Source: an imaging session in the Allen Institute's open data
# A resting visual cortex pauses and rebounds when a pattern ends or repeats

In this mouse, one of the most widely shared events in visual cortex came after a stimulus had gone. A fifth of a second after a drifting pattern disappeared, activity dropped in two thirds of the neurons. A tenth of a second later it surged back, with nothing on the screen. Two visual areas did this together, at every depth imaged. The surge came only while the animal sat still, and it was largest when the pupil was small.

The experiment was built to find cells that signal surprise when a familiar sequence is broken. Two kinds of break did produce a conspicuous response, but it was this same pause and rebound, which fully predictable events also set off. Only a small group of cells behaved as a surprise detector might, and even they may have another explanation.

## The circuit and the experiment

Primary visual cortex (V1) receives the eye's signals through the thalamus and sends feedback to it. V1 also exchanges signals with its neighbour, the lateromedial area (LM). Two-photon imaging followed 1,283 cell bodies in V1 and 812 in LM for 74 minutes, about 9.5 times a second, in a male mouse nearly three months old. Each area was sampled at four depths: 65, about 190, about 300 and about 400 µm, roughly from the top of layer 2 to upper layer 5.

The calcium indicator, jGCaMP8s, was concentrated in cell bodies and switched on through a gene common to all neurons, so excitatory and inhibitory cells are mixed. Activity is given as percentage fluorescence above a cell's baseline (ΔF/F), and changes as percentage points.

The mouse had no task and ran for 18% of the time. In this first session of the protocol it saw a sequence of full-screen drifting stripes, or gratings, 1,248 times in 28 minutes. The order was 90°, 45°, 0°, 45°, then grey, each for 0.27 s. In 11% of sequences the third item was replaced, in one of four ways. Single gratings in 14 directions came before and after the sequence. Later came a gapless stream of gratings in random order, one grating shown with irregular gaps, a grating replaying recorded motion, a movie and small patches.

The cells saw well. Direction tuning was reproducible in 69% of them, and either area alone identified which of 14 directions was shown on 86–87% of held-out trials. Everything measured below comes from this one animal on one day.

## Two areas pause and rebound together

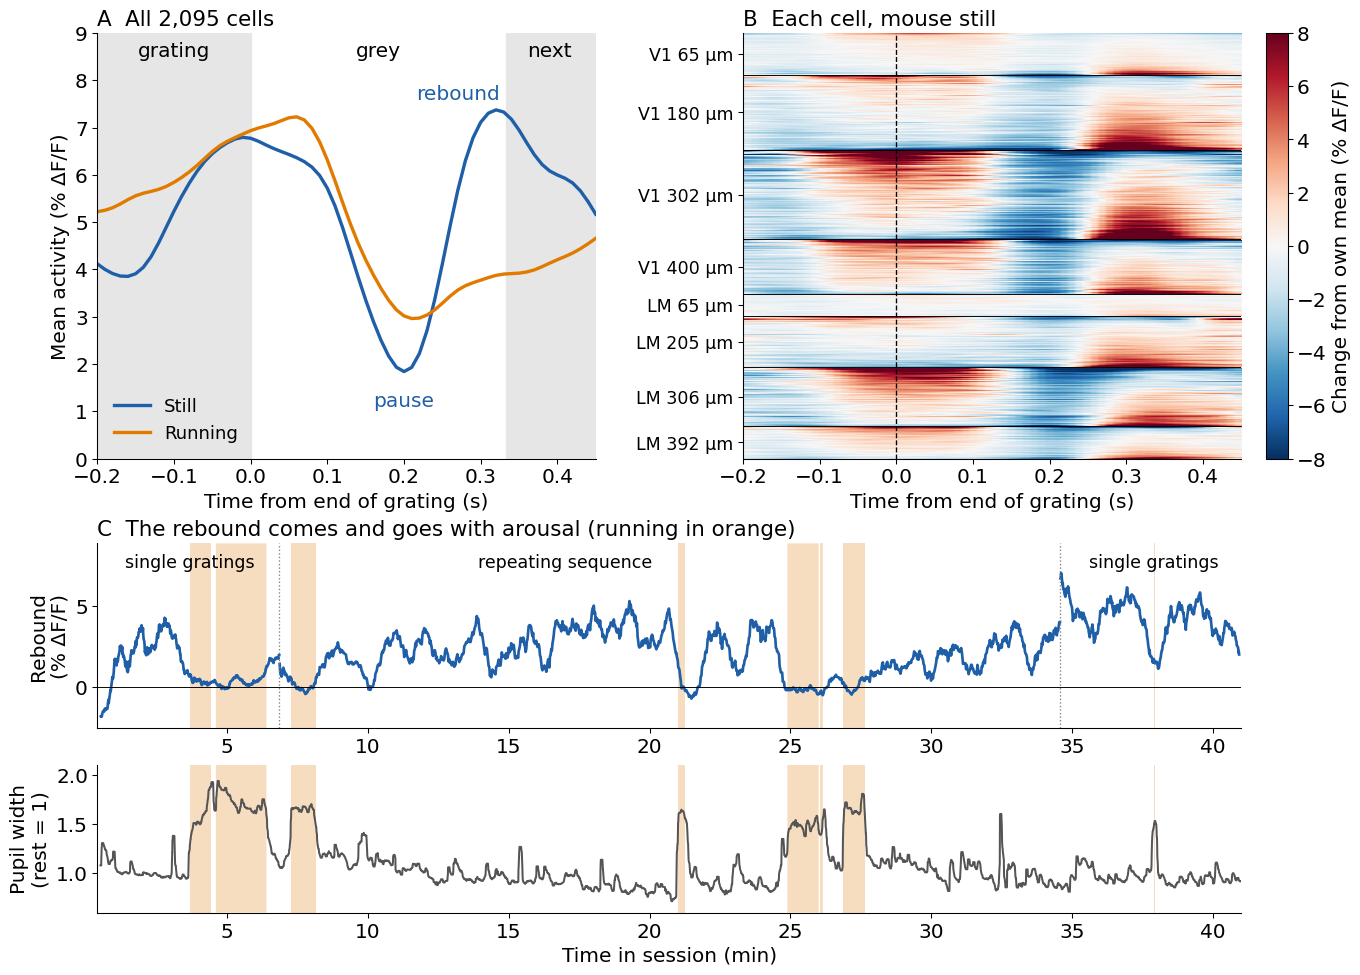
When a single grating ended and the mouse was still, mean activity fell from 6.8% to a trough of 1.8% at 0.20 s. It then climbed to 7.4% at 0.32 s, slightly higher than the grating had left it (panel A). Across 751 gratings, 65% of cells fell reliably, 72% rose reliably out of the trough, and 44% did both. At randomly shifted times, none did either. Endings were not the only trigger. In the still mouse, the start of a grating caused a shallower dip after the same delay in 64% of cells, the first trough in panel A.

The fall after a grating was most widespread in the deeper tissue, where 83% of cells at 300–400 µm took part, against 42% nearer the surface (panel B). The dim signals at 65 µm may exaggerate that gap. All eight planes reached bottom between 0.19 and 0.22 s, too close together to name a leader. A large rebound in V1 went with a large one in LM on the same trial, with a correlation of 0.69. The two areas fluctuated together just as closely at arbitrary moments, so this coupling is a general feature of the resting cortex.

The rebound was more than the grating's own cells resuming. It tended to be strongest in cells that gratings drove least. Nor was it a response to the next grating, since it was just as large when that grating was withheld. It also appeared when the gaps were irregular, so it does not need a predictable beat. Its size did vary about fourfold with the direction just shown, so it may be partly a visual response to the stripes vanishing. Blinks and eye movements did not accompany it. Even after all the surrounding glow was subtracted from each cell, 52% still paused and 57% still rebounded.

Other work suggests a mechanism. Electrical stimulation of deep cortex in awake mice produces about 120 ms of silence and then a rebound, led by bursts in the thalamus and weakened by running (Claar and colleagues, 2023). Mouse visual cortex also has a 3–5 Hz rhythm tied to its loop with the thalamus (Nestvogel and McCormick, 2022). My guess is that the end of a grating sets off one cycle of that loop: thalamic cells are inhibited, then burst on release. The thalamus was not recorded, and the imaging was too slow to follow such a rhythm properly.

## Arousal switches the rebound off

Measured between short windows around the trough and the peak, the rebound averaged 3.3 points in the still mouse and 0.3 during running. Nearly all those running trials came early, when the resting rebound was only 1.8. But it vanished during running in the sequence and with irregular gaps as well, and returned after the long bouts ended (panel C above). Movement itself was not required for the change. Among still trials, the rebound was 4.7 points in the quarter with the smallest pupils and 1.7 in the quarter with the largest. The same trend held within the sequence.

The fall was less sensitive. During running it shrank from 2.6 to 0.6 points at the end of the sequence, but after single gratings it kept its full size. Part of the fall is therefore probably just the loss of visual drive, and the rebound is the cleaner mark of a resting circuit.

This fits the thalamic account, because arousal is known to depolarise thalamic cells and make them less prone to burst. The match with earlier work is imperfect, however. Einstein and colleagues (2017) found visually evoked 3–5 Hz oscillations about equally often at high and low arousal, so the event here may not be the same one.

## A repeated grating interrupts the cortex as much as a blank

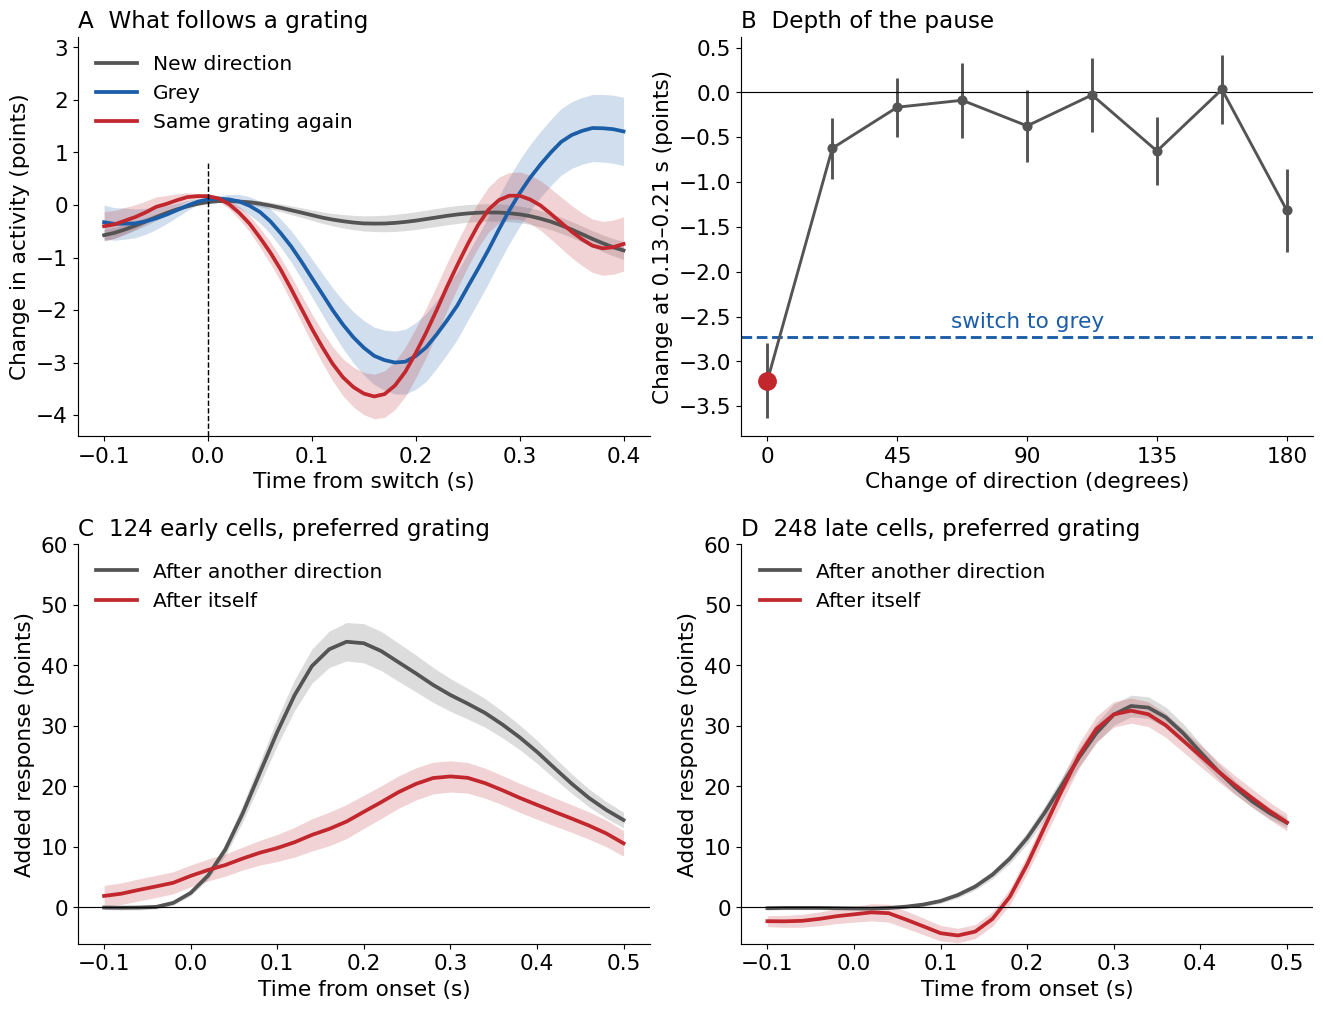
The oddest result came from the random stream, where a grating sometimes followed itself by chance. The mouse sat still throughout. A change of direction by 45° or more barely disturbed mean activity, which fell by 0.3 points as one set of cells handed over to another. A switch to grey lowered it by 2.7 points. The same grating shown again lowered it by 3.2 ± 0.4 points (mean and standard error, 67 repeats), although the screen stayed full of moving stripes (panel A).

The effect was sharply tuned. A turn of only 22.5° cut the fall to 0.6 points, while reversing the motion of the same stripes gave 1.3 (panel B). Cells that did not prefer the repeated grating fell too, so the pause reached beyond the cells that had just been driven.

A repeat also changed which cells responded. Strongly tuned cells normally came on in a reproducible order, most reaching half their peak between 0.10 and 0.25 s, with no difference between V1 and LM. On a repeat, 124 early cells lost two thirds of their initial response, from 39 points to 13, counted above the calcium left by the previous grating (panel C). The 248 late cells, which peak after the pause is over, lost almost nothing, giving 30 points against their usual 31 (panel D). Equal fatigue of every active cell cannot produce that split.

The likely trigger is physical. Each grating drifted about half a cycle during its turn, so restarting it would swap the light and dark stripes. The late cells' timing suggests that it did restart: they peaked again one presentation later, rather than one drift cycle later. Such a jump would jolt the visual pathway while recruiting no fresh set of orientation-tuned cells. Inhibition left over from the first presentation could then dominate. This is a guess, and adaptation confined to the early cells may contribute.

## A fifth of the cells climb for a second after a grating ends

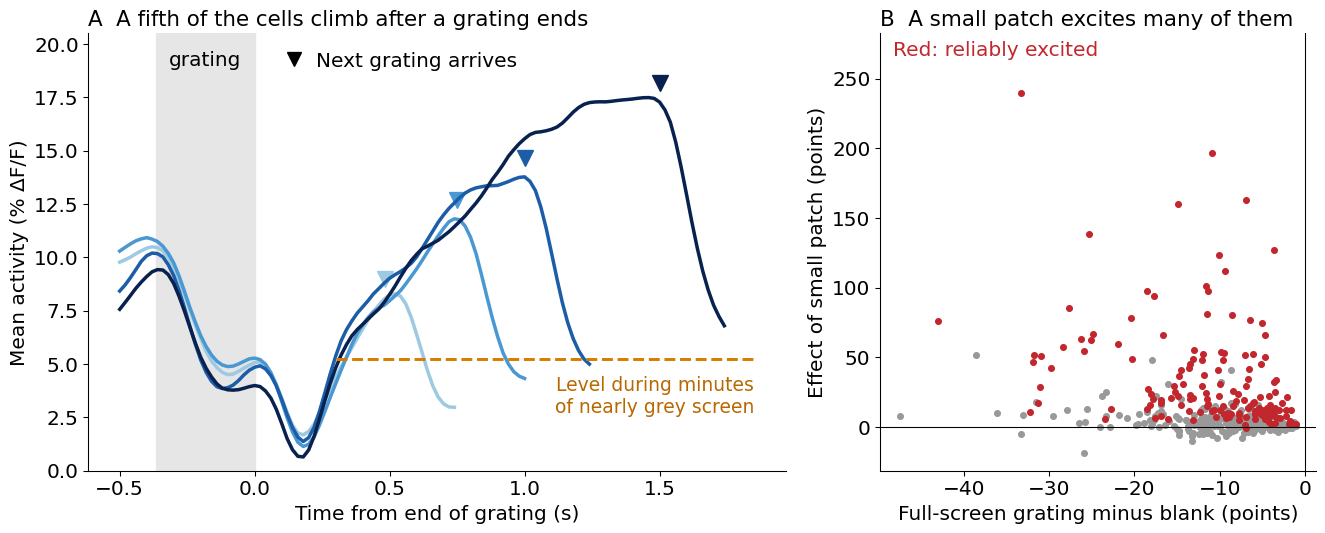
In the still mouse, the average neuron was more active when a scheduled grating was left out (7.4%) than when it was shown (5.3%). Compared with these blanks, gratings pooled over directions lowered 27% of cells and raised 10%, although a third of cells were excited by at least one direction. With heavier subtraction of surrounding glow the imbalance narrowed to 18% against 11%. It was clear only after the sequence, and was not detectable in the opening minutes or in the few running trials.

For about 390 cells, 19% of the total, all 14 directions gave less activity than a blank. They made up 11–23% of every plane. In separate trials with irregular gaps, they rose from 4% during a grating to 16% after a little over a second of grey. The typical cell was halfway up at 0.6 s. The next grating cut the climb short whenever it came (panel A).

That high level was probably not their resting state. The session had no long blank, but in its last five minutes the screen was grey except for one small patch. When the patch was far from their receptive fields, these cells sat at only 5%. The average neuron sat at 3.9%, below its level during gratings. So gratings did not clearly quieten the cortex as a whole. Rather, the grey just after a grating was unusually active.

With regular timing these cells would seem to anticipate the next stimulus, and to signal its omission by climbing further. But they also climbed when the gap was unpredictable. A slow overshoot on release from suppression is the simpler reading.

Many were also perfectly good visual cells. A 20° patch in the right place reliably excited just over a third of them, the same share as among all other cells (panel B). This pattern points to surround suppression, in which somatostatin interneurons pool activity over a wide region and inhibit their neighbours (Adesnik and colleagues, 2012). The patches also had finer and faster stripes, so size is not proved to be the cause.

## A broken sequence mostly evokes ordinary responses

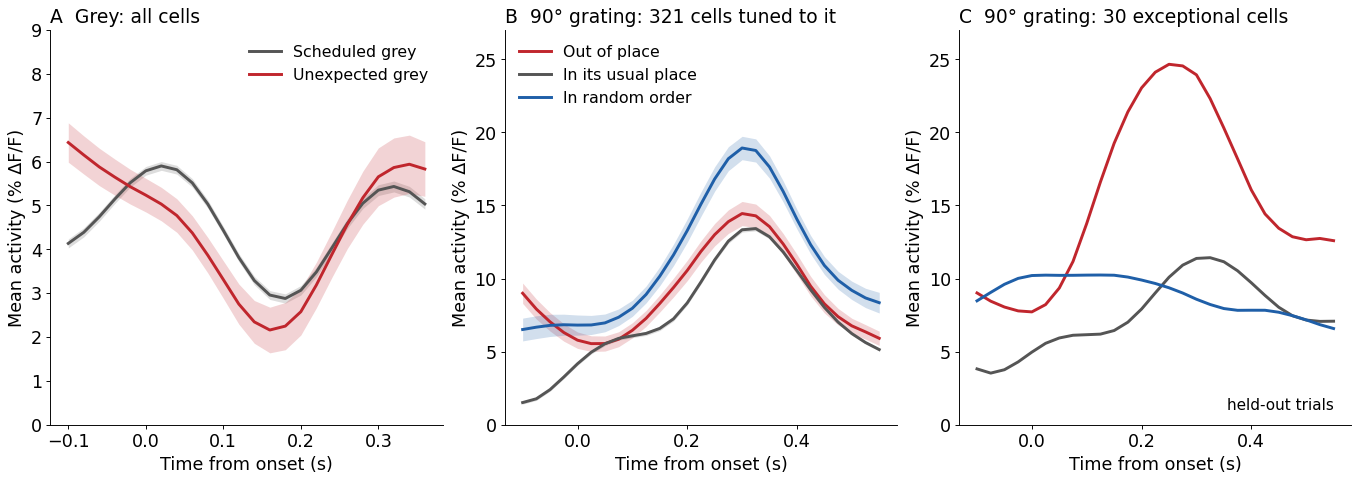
The sequence contained its own control. Grey followed a 45° grating at the end of every cycle, and occasionally it followed a 45° grating unexpectedly, in place of the third item. Both produced a pause and rebound (panel A). The falls were 2.6 points for scheduled grey and 2.7 for unexpected grey. The unexpected rebound was somewhat larger, 3.2 against 2.2 points, but within chance for 33 trials. Only nine cells were reliably more active during the unexpected grey, and five less. Cells tuned to the missing grating did not fill it in.

When the third item was replaced by another 45° grating, activity fell by 2.4 points and rebounded by 2.9. Chance repeats in the random stream did much the same, and there they broke no rule. Another break, meant to halt the stripes, seems to have shown no stripes at all. It gave a weaker dip and had no matching control.

A misplaced 90° grating looked more promising, since 595 cells responded more to it than to the 0° grating it replaced. Most of that reflects a different stimulus. The 321 cells tuned to 90° reached 11.8% when it was misplaced, 10.5% in its usual place and 15.1% in the random stream (panel B). Across all cells, the misplaced grating exceeded the expected one (7.0% against 5.6%) but not the random one (7.3%). The random stream came later, when responses were generally larger, so a modest surprise effect could be hidden. No type of break reliably widened the pupil.

Thirty cells were an exception, preferring the misplaced grating to all these alternatives. Eighteen lay in V1 at about 300 µm. Cells picked this way on half the trials reached 22% on the other half, against 9–10% for the same grating in its usual place or in random order (panel C). The five chance steps from 45° to 90° in the random stream did not drive them on average.

These cells could carry an error signal for one feature, but three things argue for caution. They ignored the other kinds of break. Their response did not grow as the sequence became familiar. And an equally selective group could be found that preferred the 90° grating in the random stream. Sensitivity to the last few stimuli could explain both groups without any learned prediction. Omission signals have been reported in V1 after four days of sequence training (Knudstrup and colleagues, 2024, preprint), so half an hour may be too little.

## Responses grew over half an hour of repetition

More than a thousand repetitions did not wear the cells down. In the still mouse, the rise and fall of each cell's activity with the sequence was, overall, 30% larger in the closing minutes than in the opening ones. The gain was greatest in V1 at 300 µm, at 45%, and absent at 65 µm in both areas. Cells identified as tuned before the sequence began gained 15–29%, or 11–26% at similar pupil size. Resting brightness changed by about 2% at most and the focus moved by 6 µm at most, which makes imaging drift an unlikely cause.

The gain was not specific to the repeated directions. Between the single gratings shown before and after, direction-specific responses grew by 22% for the three directions in the sequence and by 24% for the other eleven. The rebound grew too, from 2.5 to 3.9 points at matched pupil size, and it grew after directions that were not in the sequence.

Days of exposure to one grating are known to promote 5 Hz oscillations in V1, and these too spread to other directions (Gao and colleagues, 2021). All 14 gratings here had the same stripe width, so growing familiarity could explain the gain. So could a slow change of state, as the animal settled, that the pupil only partly reported.

## Cells that prefer stillness, and cells that follow running

Seventy-five cells responded more to a stationary grating than to any of the 14 drifting ones, in two separate tests. The three most extreme lay in V1 at 180 µm. They reached 98–125% for stationary stripes and only 17–35% for their best moving ones. They probably prefer slow change, and need a stripe to stay over the right part of their receptive field. In an experiment that halts a moving pattern, such cells could pass for error detectors.

Five V1 cells, three of them at 300 µm, followed running with correlations of 0.50–0.68, while the tissue around them did not (at most 0.17). The clearest held raised plateaus through each bout. They may be interneurons, since those expressing vasoactive intestinal peptide are known to track locomotion (Millman and colleagues, 2020), but nothing here identifies them.

More broadly, running raised activity in 51% of the deepest V1 cells and 14% of the shallowest. In LM it brightened 15% and dimmed 50%, but the surrounding tissue dimmed too, as it can when blood vessels widen. Judged by spikes inferred from fast calcium rises, LM was evenly split, with 20% of cells up and 22% down, while the depth gradient in V1 remained.

## What this session suggests

At rest, this cortex did much more than follow the screen. The end or repeat of a pattern pushed the population down and back up within a third of a second, and a fifth of the cells then went on climbing for a second if the screen stayed grey. Either process can resemble expectation or surprise. In this mouse, the stimulus shown and the one before it accounted for most of what happened when the sequence was broken.

